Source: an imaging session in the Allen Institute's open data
# Fourteen cells that listen to their whole neighbourhood, and a rewarded neuron that does not

Near one corner of a patch of mouse motor cortex, two neurons lie with their cell bodies touching. When light was aimed at any one of eight nearby, presumably excitatory cells, the first neuron responded strongly. The second responded to none of the eight. Yet the second was far from silent. It was the cell the mouse had to activate to get water, and it did so for 83 rewards in a quarter of an hour.

The two neighbours show two ways of driving a cortical cell. The first belongs to a small, scattered group that collects excitation from a few hundred micrometres around and probably returns it as inhibition. The second fires when much of the patch switches into an active state, a switch that also happens when there is no task. The mouse seems to have earned its water mainly by bringing that state on more often.

## The circuit and the experiment

In layer 2/3 of the cortex, excitatory pyramidal cells are mixed with several classes of inhibitory interneuron, which read their excitatory neighbours differently. In brain slices, synapses onto somatostatin cells start weak and strengthen during a rapid train of spikes, so a burst in one pyramidal cell can recruit them and inhibit other pyramidal cells (Kapfer et al., 2007; Silberberg and Markram, 2007). In the living mouse, parvalbumin cells can instead answer a single spike with a single, precisely timed spike (Jouhanneau et al., 2018).

This session comes from a ten-month-old female mouse in her twentieth logged session of a brain–computer interface task. One plane of primary motor cortex was imaged, 170 µm deep and roughly 830 by 420 µm across. That scale is judged from the size of cell bodies; the logged calibration would double all lateral distances. A transgene placed the light-gated channel ChRmine in excitatory neurons of the VGLUT2 lineage, while a virus supplied a calcium indicator to neurons regardless of class. Inhibitory cells should therefore be visible without being directly excitable by light. In all, 356 cells were active enough to give clear signals, and percentages refer to these. Their activity is given as ΔF/F, where 1 means a doubling of baseline fluorescence.

In the task, the fluorescence of one "conditioned neuron" stepped a water spout towards the mouse, with a lag of about half a second. The spout had to arrive within 10 seconds of a tone. The experimenter had picked a cell noted as putatively inhibitory. The 97 trials were flanked by a few minutes of rest and by two rounds of stimulation. In each round, a laser spot visited 50 presumed pyramidal cells one at a time, for 92 ms each, giving about 20 usable repeats. At 45 of the spots, a cell under the light responded clearly.

No marker identified cell types here, so the matches to known classes are inferences.

## 1. Four percent of the cells receive nearly all the visible excitation

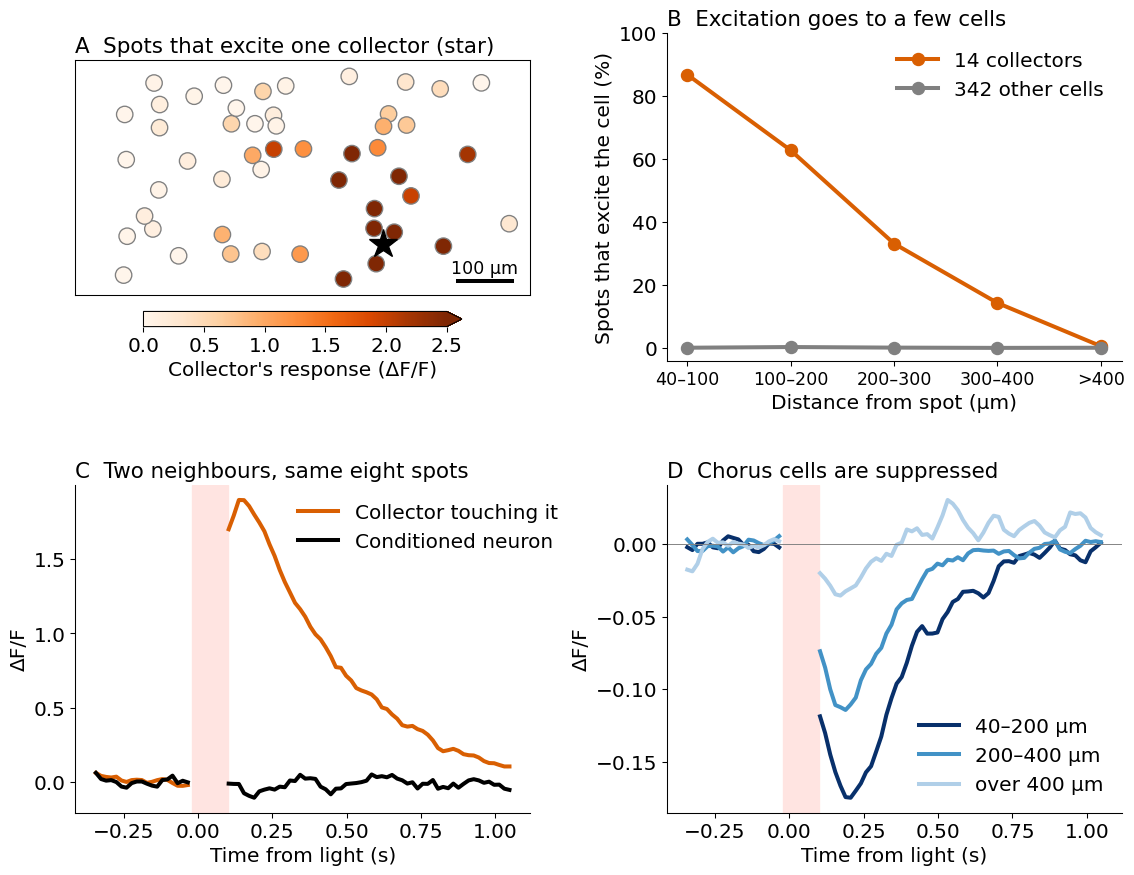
Stimulating one spot excited almost no one beyond its immediate surroundings, with 14 exceptions. These cells, which I call collectors, each responded to between 8 and 26 of the 50 spots (panel A; the pink bands in C and D mark the light). They made up 4% of the population but accounted for 214 of the 235 clear excitatory responses more than 40 µm from a spot. All 14 stood out in both rounds; with stimulus times scrambled, no cell did.

A collector responded to 87% of the spots 40–100 µm away, 63% at 100–200 µm, 33% at 200–300 µm and 14% at 300–400 µm (panel B). For all other cells the figure was 0.2% at 40–200 µm. A typical effective spot in that range doubled a collector's fluorescence, and a collector's best spot drove it to about two thirds of its largest natural signals. The typical spot recruited four or five collectors in this plane alone.

Stray light is an unlikely explanation. Twenty-one cells that were plainly light-sensitive when targeted responded to none of 307 pairings with other spots 40–200 µm away. Collectors were also late. Directly lit cells reached half their response in about 20 ms, and collectors in about 60 ms, even the two that happened to lie under or beside a spot. The tissue around the collectors did not brighten with them.

Dense local input and a delay of tens of milliseconds are what the strengthening synapses onto somatostatin cells would produce, so that is the probable identity of the collectors. The strengthening itself was not tested, because successive stimuli used different synapses. A collector driven by another spot 1.1 s earlier responded at 1.03 times its usual size.

Three of the five spots with no visible response in the target still drove nearby collectors, at half to three quarters of the usual strength. The light therefore probably also reached excitatory cells that were dim or outside the plane. The percentages may well overstate connections between single cells.

## 2. The usual effect of local excitation is suppression

Far more cells were turned down than up. Averaged over spots, 78 cells (22%) dimmed reliably in both rounds after stimulation elsewhere in the field. This is probably an undercount, since a calcium signal can only fall in a cell that is already firing.

Suppression was easy to see in a second group, which I call the chorus. These 18 cells were singled out only by how closely they fluctuated together at rest, and 15 of them proved to be suppressed. Their fluorescence fell by 0.18 ΔF/F within 0.2 s of stimulation 40–200 µm away and recovered by about 0.7 s (panel D above). The dip was still present at 300–400 µm and had nearly gone beyond that, a reach much like that of the collectors' input. A detector dazzled by the laser would not give this dependence on distance, and the surrounding tissue barely dimmed.

The chorus does not appear to be a special target. Among other cells with equally bright, clean signals, about 60% were suppressed, and they dipped almost as far, by 0.15 ΔF/F. Inhibition seems to fall broadly.

The simplest circuit runs from pyramidal cells to collectors to everyone else. Somatostatin cells are known to inhibit both pyramidal cells and other interneurons, including parvalbumin cells (Pfeffer et al., 2013). The evidence for that middle step here is modest. On repeats of the same spot, a larger collector response went with a deeper chorus dip (correlation −0.18), although the two groups showed a similar brief opposition without any light. Across spots the correlation was −0.35, or about −0.3 once the position of each spot was allowed for.

My guess is that the chorus cells are parvalbumin interneurons, because they were bright, steadily active and tightly coordinated. Against that guess, no spot more than 40 µm away detectably excited them, although parvalbumin cells receive strong local input. A spike or two followed by longer inhibition could look like pure suppression in a calcium signal.

## 3. Each group acts as a unit, and the conditioned neuron is in neither

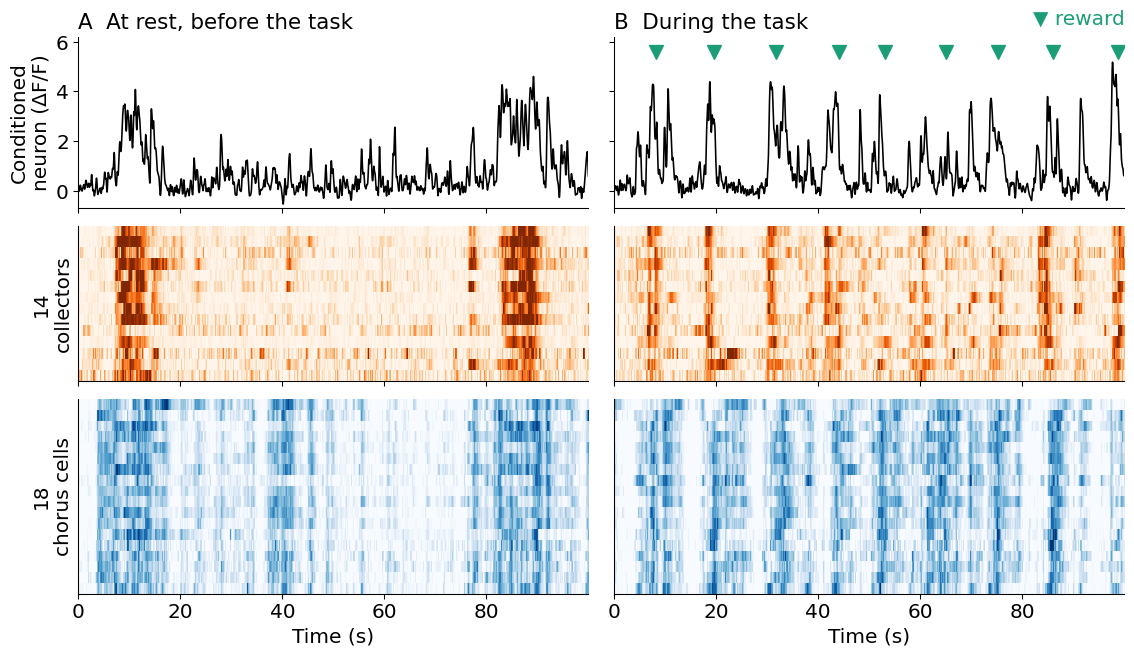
The collectors were recognised by their response to light, but they were also a team when left alone (darker colour means more activity). At rest, the average correlation between two collectors was 0.47, and it was still 0.45 for pairs more than 300 µm apart. In the task it was 0.37. Pairs of other cells with similarly clean signals averaged 0.05. Chorus cells correlated at 0.64, as expected from how they were chosen, and at 0.58 during the task.

The two groups shared the large events at rest, and cells from different groups correlated at about 0.3. With the fluctuation shared by the wider population set aside, that fell to about 0.05, while collectors still correlated at 0.38 and chorus cells at 0.49. Collectors were mostly quiet between large events, whereas the chorus also followed smaller ones. Cells that pool many local inputs should resemble one another, although agreement over such distances suggests shared outside input too. Somatostatin cells deeper in motor cortex act in synchrony while mice learn lever pressing (Lee et al., 2026).

The conditioned neuron rose with both groups, correlating with their members at 0.4–0.5 at rest, but responded to stimulation like neither. The eight spots within 200 µm changed its signal by −0.04 ΔF/F, with an uncertainty of ±0.06. The same spots raised the collector touching it, whose centre was about 9 µm away, by 1.6 (panel C of the first figure). None of the 50 spots detectably excited it. Position alone does not decide what a cell responds to. If the conditioned neuron is inhibitory, it is probably of a different kind from the collectors. It might be a cell driven mainly by distant or arousal-related input, as VIP interneurons are thought to be, but that is a guess. Most pyramidal cells would be equally unresponsive.

## 4. The rewarded bursts are part of a field-wide event that came before the task

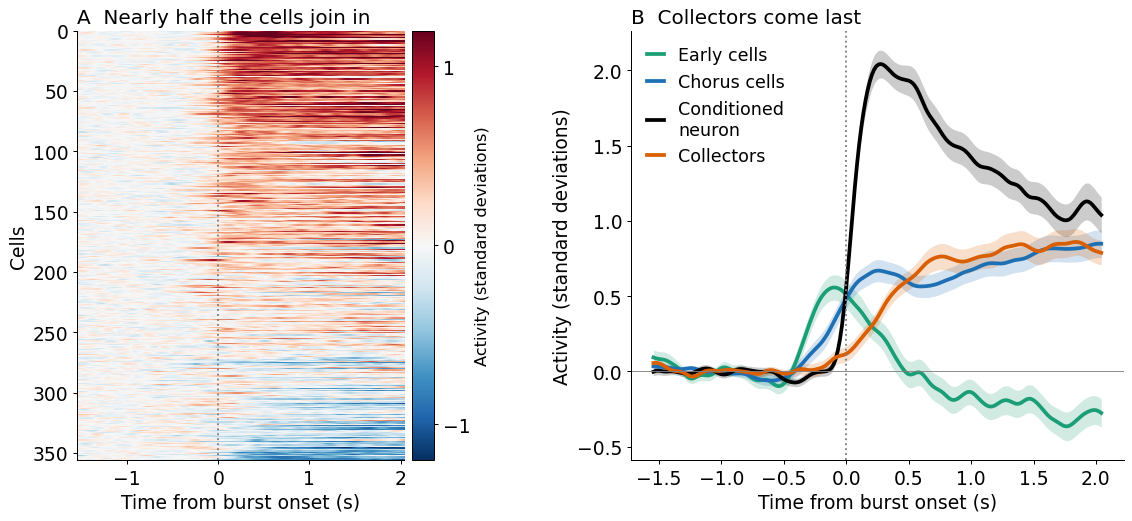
When the conditioned neuron began a burst during the task, 162 of the other 355 cells (46%) increased their activity within a second, and 18 decreased it (panel A). At arbitrary times, no more than three cells appeared to change. Twelve of the 14 collectors and 17 of the 18 chorus cells joined in. Movement of the image is a poor explanation. While the conditioned neuron's raw fluorescence doubled, the tissue around it changed by 3% and bright inactive structures by a median of 2%.

This coupling existed before the day's first trial, though earlier training may have shaped it. The relation between the conditioned neuron and cells more than 100 µm away, measured only during the preceding rest, predicted its activity throughout the task with a correlation of 0.70. Predictions shifted in time reached at most 0.10.

What the task changed was how often the event occurred. At rest, the population entered the active state two to four times a minute, occasionally for as long as 10 seconds, and spent 13–14% of its time there. In the task it did so about nine times a minute, typically for 2 seconds, and spent a third to a half of its time there, depending on how the state is delimited. It appeared in the last two seconds of the spout's approach on 81 of the 83 rewarded trials, against about 70% of arbitrary two-second stretches.

The likeliest cause is a body movement or a surge of arousal, but neither measurement was available. A similar pattern appeared in the 60 bursts that began well away from any recorded lick or trial start, so drinking does not explain it, although licks at a spout still out of reach went unrecorded. A larger study of this task found that learning changed few cells (Daie et al., 2026, preprint), which leaves room for a chosen cell already tied to a widespread event.

## 5. In the task, the event unfolds in order, with the collectors last

Across 99 bursts that followed a quiet spell, the cells came on, on average, in sequence (panel B above). Seven early cells, chosen and timed on separate bursts, reached half their peak 0.33 s before the conditioned neuron's burst began. The chorus rose with the conditioned neuron or slightly before it. The collectors reached half their peak 0.26 s after burst onset. As the collectors rose, the early cells fell back, some of them to below their starting level.

The collectors' delay was the same in the first and second halves of the task, and it remained when events were timed from the collectors' own rise. The conditioned neuron peaked roughly 0.8 s before the first lick, and the collectors peaked around the lick itself. The few events at rest had no consistent order, and in several of the largest the collectors rose before the conditioned neuron's main burst.

One reading of the task sequence is that an incoming signal starts the early cells and the chorus, local pyramidal activity builds, and the collectors then respond and cut off the opening phase. The order is measured, but the causal links are conjecture, and input tied to the approaching spout or to licking could also make the collectors late. Natural events are also more than scaled-up local stimulation, because they raised the chorus whereas stimulation lowered it.

The active state did not make collectors easier to recruit. When stimulation happened to arrive during it, the added response was smaller in most of the 14 cells, typically by 10–25%. The directly lit cells lost 4% at most. Collectors were already active then, so saturation of their firing or of the indicator could explain this.

## 6. As the task hardened, the bursts grew a little and drifted away from the cue

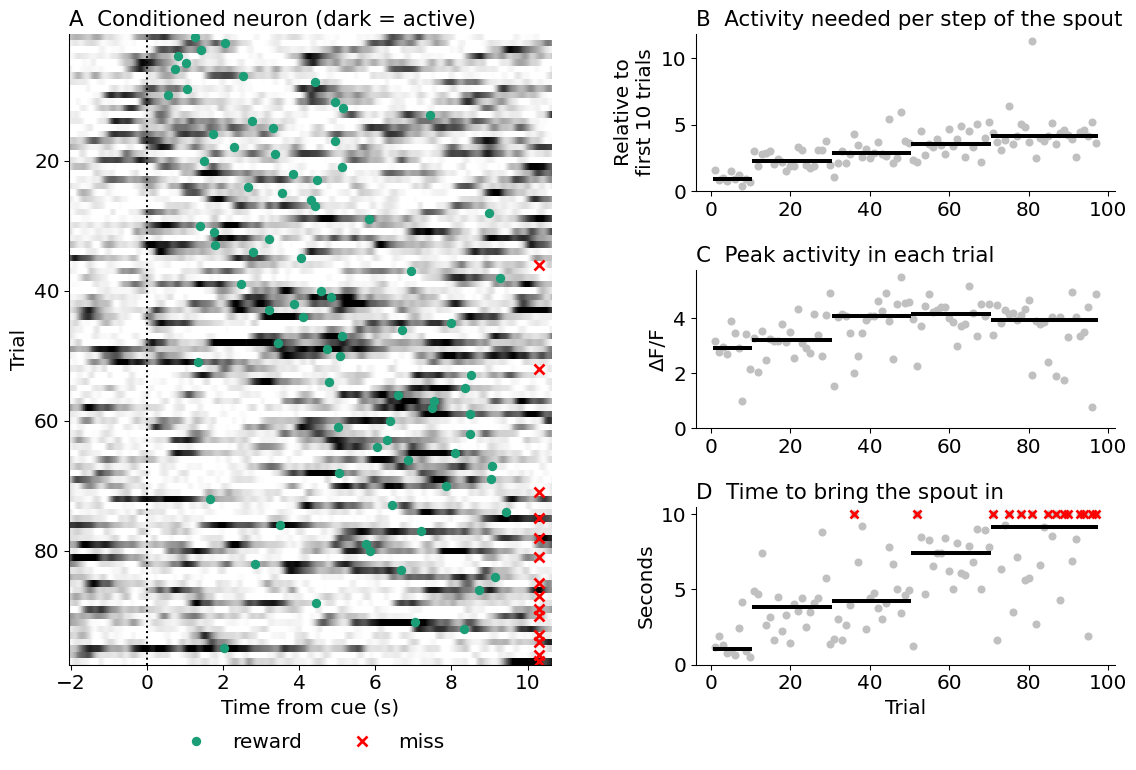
Judged by success alone, the mouse got worse. She was rewarded on 68 of the first 70 trials and 15 of the last 27. The median time to bring in the spout rose from 1.1 s in the first ten trials to 9.1 s in the last 27, counting misses as 10 s (panel D). But the task itself changed. The activity needed for each step of the spout jumped about 2.5-fold after trial 10 and reached four times its starting value by the end (panel B). The jump looks like an unlogged adjustment, while the later creep could be drift in the control signal.

The conditioned neuron partly kept up. Its peak in each trial rose from 3.2 ΔF/F in the first 30 trials to 4.1 in the next 40, and then levelled off (panel C). Over stretches of equal length it grew by about a quarter, while the typical cell barely changed. This is only modest evidence of learning specific to that cell. Depending on the measure, some 30 to 80 other cells grew by a larger proportion, and the conditioned neuron had already reached 4.6 at rest. Still, the mouse was doing more than waiting. Under the late, hard setting, resting activity would have earned a reward on only about a quarter of trials. She achieved 95% in trials 51–70 and 56% afterwards.

The larger change was in timing (panel A). In the first 30 trials, a large burst came within 1.5 s of the trial's start on 22 of the 29 trials that followed a reward. From trial 51 on, this happened on 7 of 35. The median wait for the first large burst grew from 0.5 s to 4.2 s. Population events also became rarer, falling from 11.5 to 6.8 a minute between the first 30 trials and the last 27, although the conditioned neuron's average activity was higher at the end. The growing delay ran against the mouse's interest. Fading thirst or growing effort would explain it, although she still licked about 14 times per reward.

In this late phase the conditioned neuron averaged 1.25 ΔF/F at the start of the 12 trials that followed a miss, against 0.47 after a reward. That could be renewed effort, or follow from the standard rule of waiting for the neuron to fall quiet after a reward.

## 7. The map of local input survived the task

Each collector preferred much the same spots before and after the task, with a correlation of 0.93 between the two maps. Collector responses were 15% smaller in the second round, but the directly lit cells had weakened by 12%. Most of the collectors' decline developed during the second round rather than across the task, suggesting that stimulation gradually weakened. The conditioned neuron gained no detectable input.

The chorus dip shrank more, from 0.19 to 0.12 ΔF/F. Chorus cells were also 20% dimmer between stimuli by then, so they may simply have had less firing to lose. Daie and colleagues did find changes in local influence after learning, comparing maps across days. Fifty spots in one plane sample too few of a cell's inputs to exclude such changes here.

## What this adds up to

In this one mouse, brief excitation of spots in layer 2/3 produced a very uneven reply over a radius of 300–400 µm. Taken together, the 50 spots strongly activated one active cell in twenty-five and suppressed more than one in five. The strongly activated cells behaved as a single group and, during the task, arrived a quarter of a second late, as a feedback brake would. The neuron that controlled the spout stood outside this loop, as far as stimulation could show. The mouse appears to have reached it through a widespread state that she could already produce, and her success fell as that state became rarer and bought less.

